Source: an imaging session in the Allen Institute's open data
# A motor cortex neuron gains a burst that comes too late to pay

For 22 minutes, one neuron in a mouse's motor cortex controlled a water spout. When the cell was active, the spout slid towards the mouth. Such training is meant to make the cell fire more while firing pays. This cell did change, but elsewhere in the trial. It came to give a second burst about three quarters of a second after the water arrived, when the spout had nowhere left to go. That burst followed 31% of rewards in the first third of the session and 91% in the last. Meanwhile the bursting that could earn water declined.

The cell did not act alone. It belonged to a group that was already bursting together before the task began, and outside events seem to shape that group's timing. The water briefly stopped the cell, and the start tone was followed by a spell in which new bursts almost never began.

## The circuit and the task

The cells lay 150 micrometres deep in primary motor cortex, in the upper part of layer 2/3. This layer combines sensory and other cortical input and excites layer 5, which carries commands to the brainstem and spinal cord. Its neurons can be trained by reward, singly or in small groups (Hira and colleagues, 2014; Clancy and colleagues, 2014).

The mouse was a head-fixed, water-restricted male about 15 weeks old. It carried a Cas9 transgene, but the records name no gene edit, cell type or training day. A two-photon microscope read calcium-dependent fluorescence, a proxy for firing, 58 times a second from 24 hand-picked spots. Two overlapped, which leaves the conditioned neuron and 22 neighbours. Activity is given here as brightness above each cell's current resting level, so 100% means a doubling.

About 100 seconds of spontaneous activity came first, then 126 trials. Each began with a brief tone. The conditioned neuron had 10 seconds to bring the spout 7 mm, at a speed set by its brightness, and a lick then released water. The spout's drive followed this cell more closely than any other. The spout withdrew just before the next tone, which came about 4 seconds after water or 3.5 seconds after a miss. After water, but not after a miss, the cell first had to be quiet for 0.2 seconds.

The mouse earned 95 rewards, in a median of 5.5 seconds, and collected every one. The experimenter twice made the task harder, cutting spout speed per unit of brightness to 75% of its starting value at trial 23 and to 69% at trial 84. Licks were recorded, and brain displacement about once a second. No measure of pupil or limb movement was available.

## Water brings a pause, then a second burst

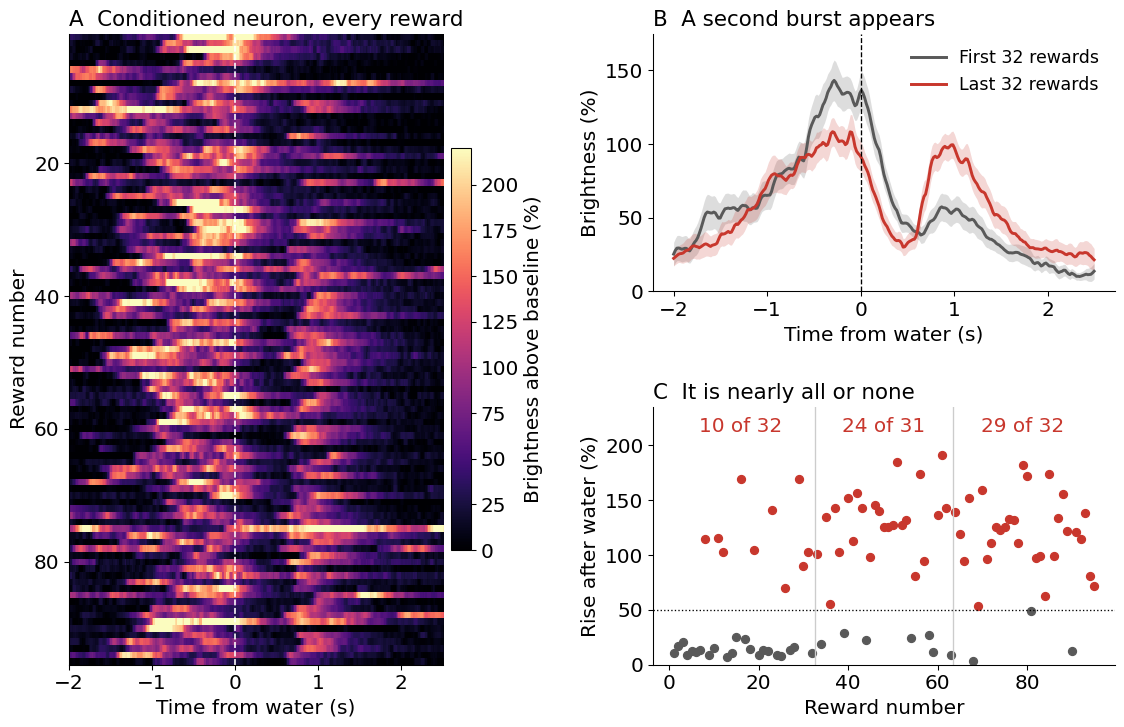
The burst that earned water typically began 1.4 seconds before it and peaked at about 180%. Once water came, the conditioned neuron stopped. Over all 95 rewards it made just one sharp rise between 0.1 and 0.5 seconds after water. Between 0.5 and 1 second it made 58, and in the following half second only 6.

This second burst reached half its height a median of 0.74 seconds after water, with a standard deviation of 0.15 seconds. Its delay did not depend on how long ago the first burst had begun. The clock therefore seems to start with the water, or with the drinking.

It was nearly all or none (panel C). When present, it raised brightness by a median of 126% of the resting level, and this size did not change over the session. Its probability did. It followed 10 of the first 32 rewards, 24 of the next 31 and 29 of the last 32, a trend that none of 10,000 reshufflings matched. The sharpest change came about six minutes in, just after the first speed cut had been followed by six misses in eleven trials. From then on, 84% of rewards brought a second burst. Unrewarded bursts in the same period were followed at a matching delay by another only about 29% of the time, or 37% for large ones.

Licking does not explain the change. The tongue ran at 7.7 to 8.0 licks a second early in each drink in all three thirds of the session. The rate was the same whether or not the second burst occurred.

Brain motion is a more serious rival, because the tissue shifted by several micrometres when drinking began. A mostly silent neighbour dimmed by 11 to 12% during the pause. But this dimming was constant across the session, and the same with or without a second burst. Displacement along one axis grew with time, yet it did not distinguish the two kinds of reward either. The burst also rose from near the resting level and faded over about 0.4 seconds, as a calcium signal should.

A few other cells took part. Thirteen of the 22 neighbours brightened at the moment of the second burst, but only about five did so clearly more than after rewards without one. The average rise was 6%, against 19% with the cell's ordinary bursts, and some of so small a rise could be background light or tissue settling back. No neighbour's response after water grew as clearly as the conditioned neuron's.

The mechanism is a guess. An event of fixed size that becomes more likely, and involves several cells, looks like a discrete action entering the animal's routine. The mouse may make a movement that drives the cell, freeze as it starts to drink, and then reposition a paw. Alternatively, drinking may briefly inhibit the group, which rebounds more readily as reward strengthens its connections. A single session cannot show that conditioning caused the change at all.

## The conditioned neuron belongs to a group that was already there

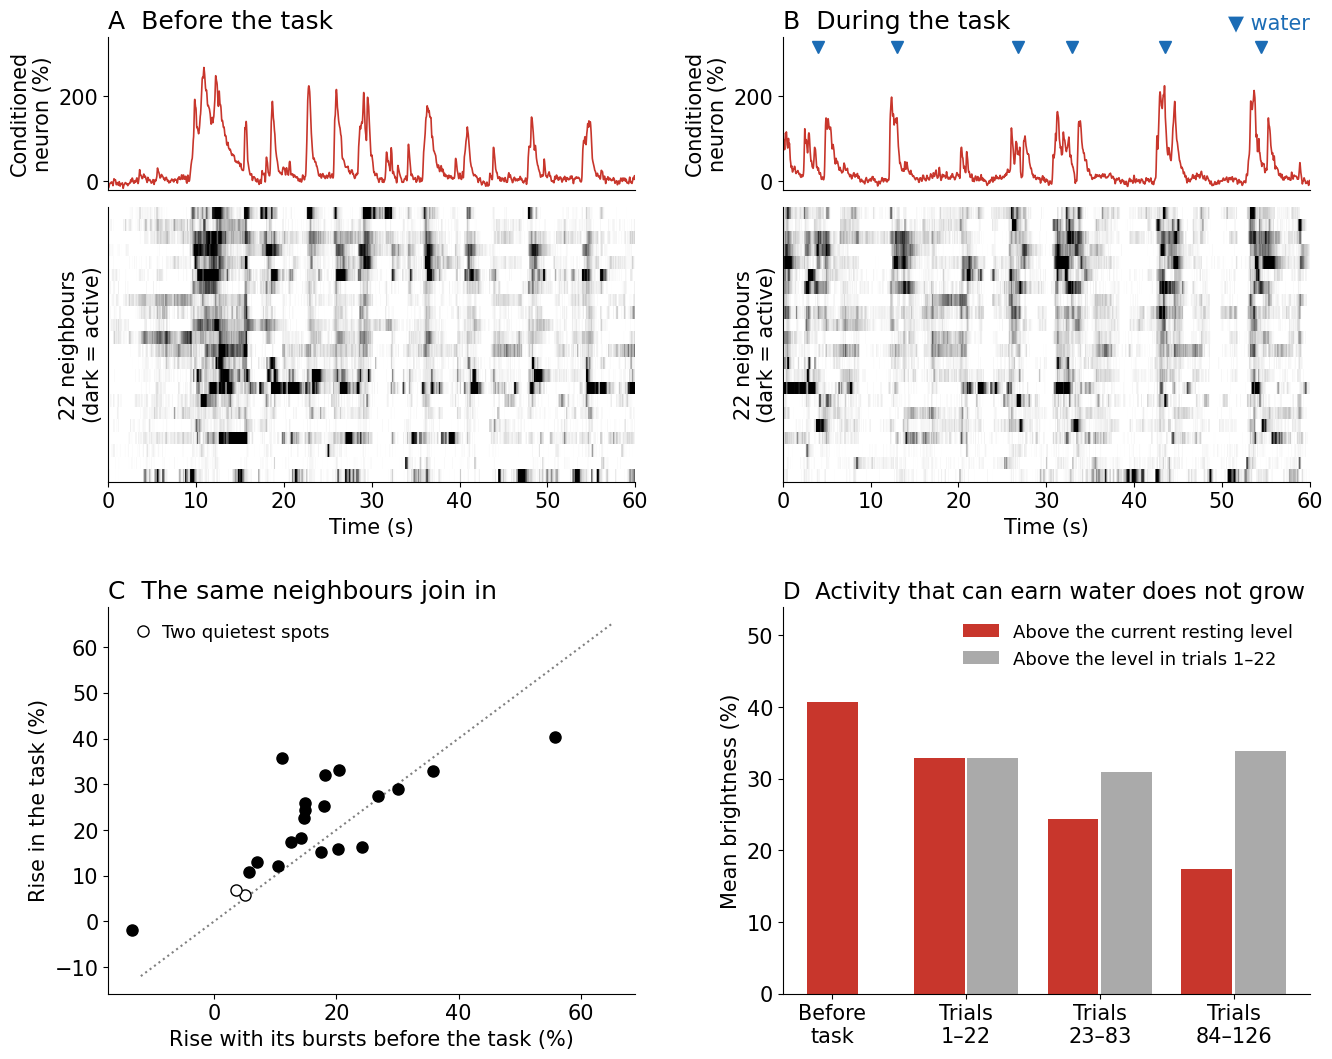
Away from tones and rewards, the cell began 116 bursts out of silence. The neighbours' average brightness rose with 114 of them, and 21 of the 22 neighbours rose reliably. Together they predicted 63% of the variance in the cell's activity in held-out stretches of the session, and nothing when shifted in time. Their simple average predicted 54%, so most of what they share is one common rise and fall.

The conditioned neuron did not lead. The group's signal began to creep up about 0.1 seconds earlier, though the two reached half height almost together. The cell joined most of the group's events. It may be recruited once shared input is strong enough, although an indicator that misses the first spikes would look the same.

This arrangement predated the task (panels A to C). Pairs of cells that were correlated beforehand stayed correlated during it: the two patterns matched at 0.89, or 0.64 with the common signal removed. The relation between the neighbours and the cell in the spontaneous period predicted its task activity equally well in each third of the session, with correlations of 0.75, 0.79 and 0.77. The cell showed no sign of separating from its group.

Some of this sharing is optical, since every spot collects light from surrounding axons and dendrites. The two quietest spots rose by 6% with each burst, against 20% for the typical neighbour, so background may supply about a third. Eighteen neighbours rose by clearly more than those two. Measured brain displacement predicted 11% of the cell's variance. The cells were also chosen by hand, so the group may be less dominant in the tissue at large.

The likeliest common input is body movement, which is known to shape activity across the mouse brain and especially in motor regions (Wang, Kurgyis and colleagues, 2025). If so, the mouse moved the spout by doing something it already did.

## The activity that paid did not grow

The conditioned neuron was busiest before the task. It began about 10 bursts a minute in the spontaneous period and 6.6 in the task. Had that spontaneous activity driven the spout, it would have succeeded in about 90% or more of 10-second windows, even at the hardest setting. The sample is short, and the cell may have been picked because it was lively, but the task seems to have asked for nothing new.

While the spout could move, the cell's mean brightness was 33%, 24% and 17% at the three successive settings (panel D, red). Activity over the whole trial cycle fell much less, from 31% to 26%, partly because it had moved. In the first six minutes, 65% of the cell's activity came while it could earn water and 16% in the few seconds after water. Later the shares were 50% and 28%.

The apparatus saw no such decline. The cell's resting brightness crept up by 14%, unlike its neighbours', and this counted as activity. The spout's idle creep doubled, to about 0.4 mm a second. Measured from the starting level, brightness held at 33%, 31% and 34% (grey). Without the drift, whose cause is unknown, a replay of the last 43 trials yields 21 successes instead of 29.

Success fell from 95% to 77% to 63% of trials, but the speed cuts are enough to explain that. In a rough replay at the hardest setting, the first 22 trials succeed only 64% of the time.

The bursts were not well aimed at the trials either. Replaying the recorded activity from random starting times gives 73% success, against 77% from the real tones. This comparison is somewhat harsh, since random windows can profit from second bursts that only rewards produced.

Earlier work offers a reason why nothing grew. Hira and colleagues (2014) found that mice raised the activity of target neurons unrelated to a practised movement. When the target was tied to that movement, they simply carried on moving. A cell that already succeeds on 21 of its first 22 trials gives little cause to change. Fading thirst may have added to the decline, since drinks shortened from about 21 licks to 16.5 in the last third.

## The tone excites the group, then new bursts stall

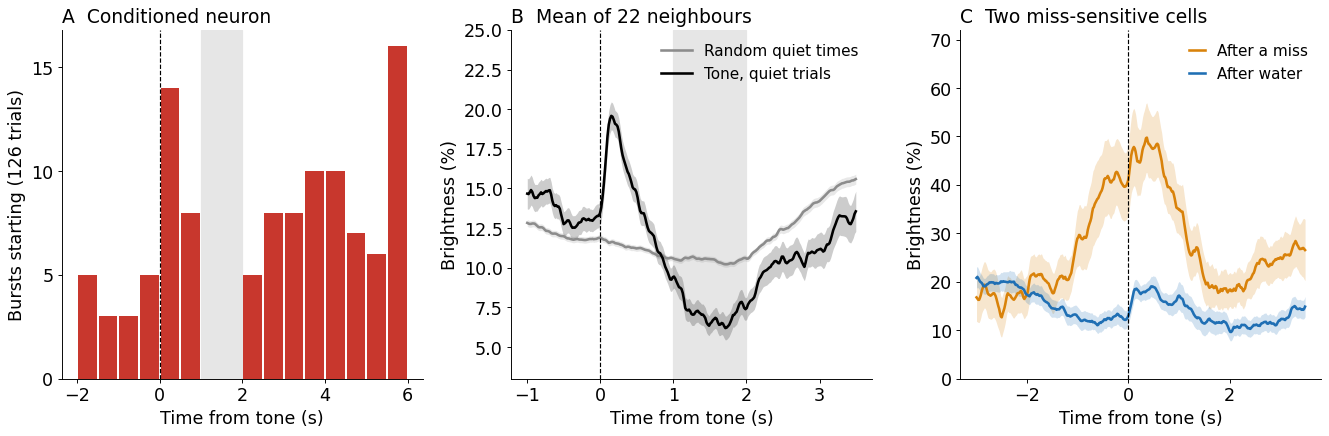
The tone reached this patch of cortex quickly. Eighteen of the 22 neighbours responded. Their average rose by about 7% of resting brightness, was halfway up in under 0.1 seconds and peaked at 0.17 seconds. On 22 trials the conditioned neuron began a burst within the first second. Nineteen of those were rewarded, in a median of 2.1 seconds, against 6.3 seconds for other rewarded trials.

Then came a gap. **Between one and two seconds after the tone, the conditioned neuron almost never began a burst out of silence.** Panel A counts none in 126 trials, where chance predicts about 14, and looser definitions of a burst add only a few. In 2,000 random shifts of the tone times, no one-second interval was ever empty. The cell was not switched off, however. When already active it went on firing, with 23 sharp rises in that second. Over all trials its brightness then averaged 22%, against 24% in the second before.

The neighbours shared the lull. On 87 trials without an early burst, their average sank to 7%, compared with 10% at random moments when the conditioned neuron was equally quiet. It was lower in 21 of the 22 and reached bottom at about 1.7 seconds. The lull is not just the aftermath of drinking, because it also appeared after missed trials, when there had been no water.

So the signal to begin was followed by the part of the trial least likely to start a burst. The tone might trigger a brief orienting movement and then stillness, as the mouse waits for the spout. It might instead recruit slow inhibition in cortex or thalamus. That an active cell fired straight through the gap favours the behavioural account, but only a record of the body could decide.

## A miss changes the start of the next trial

Nothing marked the deadline of a failed trial except that the spout stopped, and no cell responded reliably at that moment. The difference emerged two to three seconds later, around the time the spout withdrew (panel C).

In the first second of a trial, six neighbours were more active if the last trial had failed. The two clearest averaged 50% and 39% after a miss, against 19% and 15% after water. Their rise began about a second before the tone, when the conditioned neuron too was brighter after a miss, at 29% against 8%. The rule demanding quiet only after water could contribute. But the two cells' difference survived, at about half the size, on trials in which the conditioned neuron stayed quiet. The effect in the other four weakened or vanished, so it may reflect general restlessness.

From that first second of activity, the recorded cells ranked a held-out trial after a miss above one after water 78% of the time. Misaligned trial histories never exceeded 66%. A single intervening reward erased the trace. It brought no clear benefit: the mouse succeeded on 80% of trials after a miss and 74% after water.

A miss may also have primed the second burst. It followed 22 of 24 rewards that came straight after a miss, against 41 of 70 that came after another reward. Misses were commoner late, but a smaller difference persisted after the first six minutes, at 20 of 20 against 36 of 47.

Motor cortex neurons that distinguish success from failure are known from grasping rats (Viaro and colleagues, 2025). The cells here need not be computing an error, however. A mouse that has just drunk differs in posture and arousal from one that has waited more than 13 seconds for nothing. Cells that are suppressed by drinking and otherwise respond to the trial's restart would look much the same.

## A few cells divide up the reward, and one stands apart

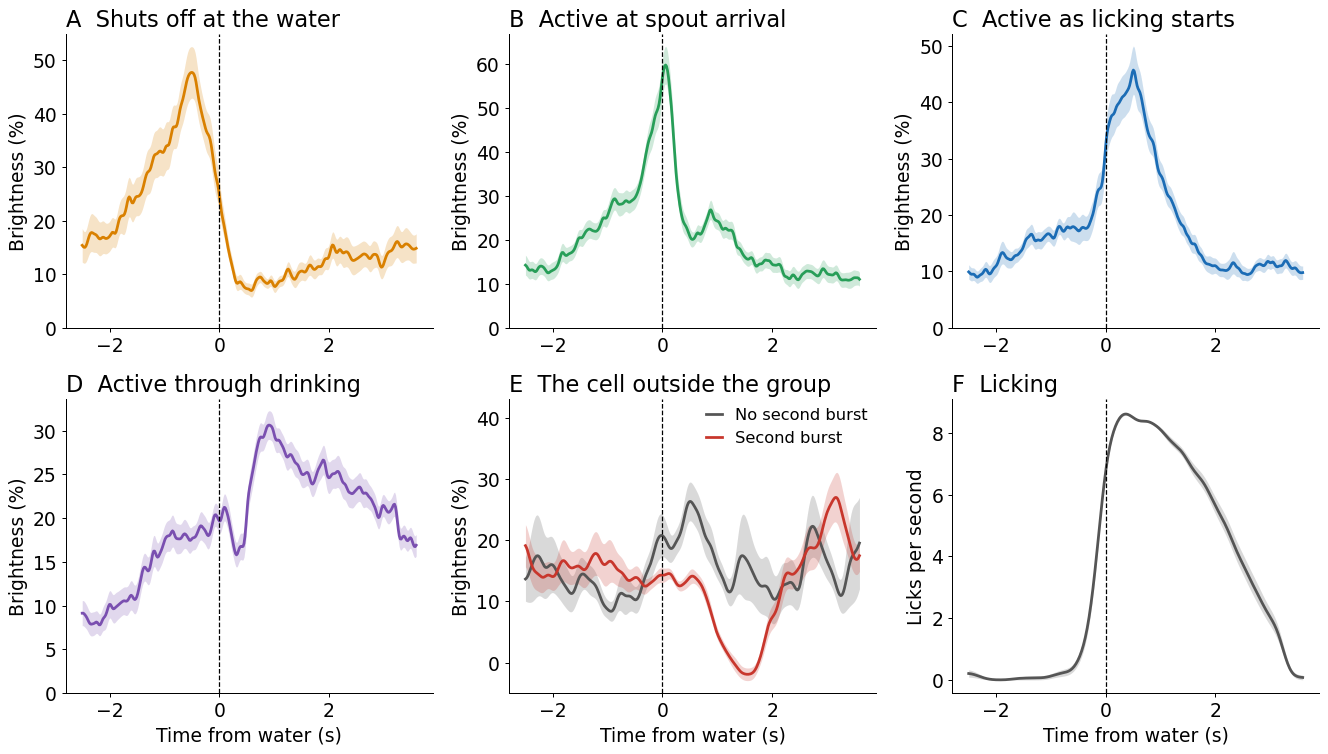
Beneath the common rise and fall, some neighbours had their own moments. The most miss-sensitive cell (panel A) peaked half a second before water. It then shut off, from 43% to 9%, and was lower after water on 92% of rewards. Its rise need not signal coming water, since it rose as much with unrewarded bursts, and then stayed on for seconds. What marks the reward is the shutting off.

A second cell (B) gave a narrow peak, about 0.4 seconds wide, as the spout arrived. It rose before the water did, so it may register the spout's touch or the reach of the tongue. A third (C) switched on as licking began and peaked at 0.5 seconds. It also responded in four of six bouts of licking that brought no water, which hints at the mouth's movement more than at reward. A fourth (D) stayed at about twice its earlier level through most of the drink. Differences this marked cannot come from one shared background glow. They suggest separate sensory and motor inputs laid over the common drive.

The most unusual cell (E) stood outside the group. It was far from silent, with about 14 events a minute. Yet the other cells together predicted only 1% of its variance, against about half for the typical cell. Its clearest link to the task was a pause in mid-drink. Between 0.75 and 2 seconds after water it gave 12 events where chance predicts 28. Its brightness dipped by a median of 13% of rest when the conditioned neuron gave a second burst, and by 5% when it did not. Whatever drives that burst may inhibit this cell. But the spot also dimmed when it had no event to fade from, so part of the dip could be optical.

## What this session suggests

In this one mouse, reward was attached to a cell that was already part of a frequent, widely shared event. Twenty-two minutes of conditioning neither made that event more frequent nor freed the cell from it. What changed was the sequence around the reward: a burst, a pause at the water, and an increasingly dependable second burst.

Hira and colleagues found that neighbouring cells active just before reward gained activity, while those active after it lost activity. The neighbours here showed no reliable trend of that kind, and the conditioned neuron gained its burst after the reward. That need not contradict them, since they tested the weakening at a longer delay, 2.5 seconds. The most economical guess is that the cell's firing follows a movement routine, and that the routine acquired an extra step. A view of the forelimbs three quarters of a second after water would test this directly.

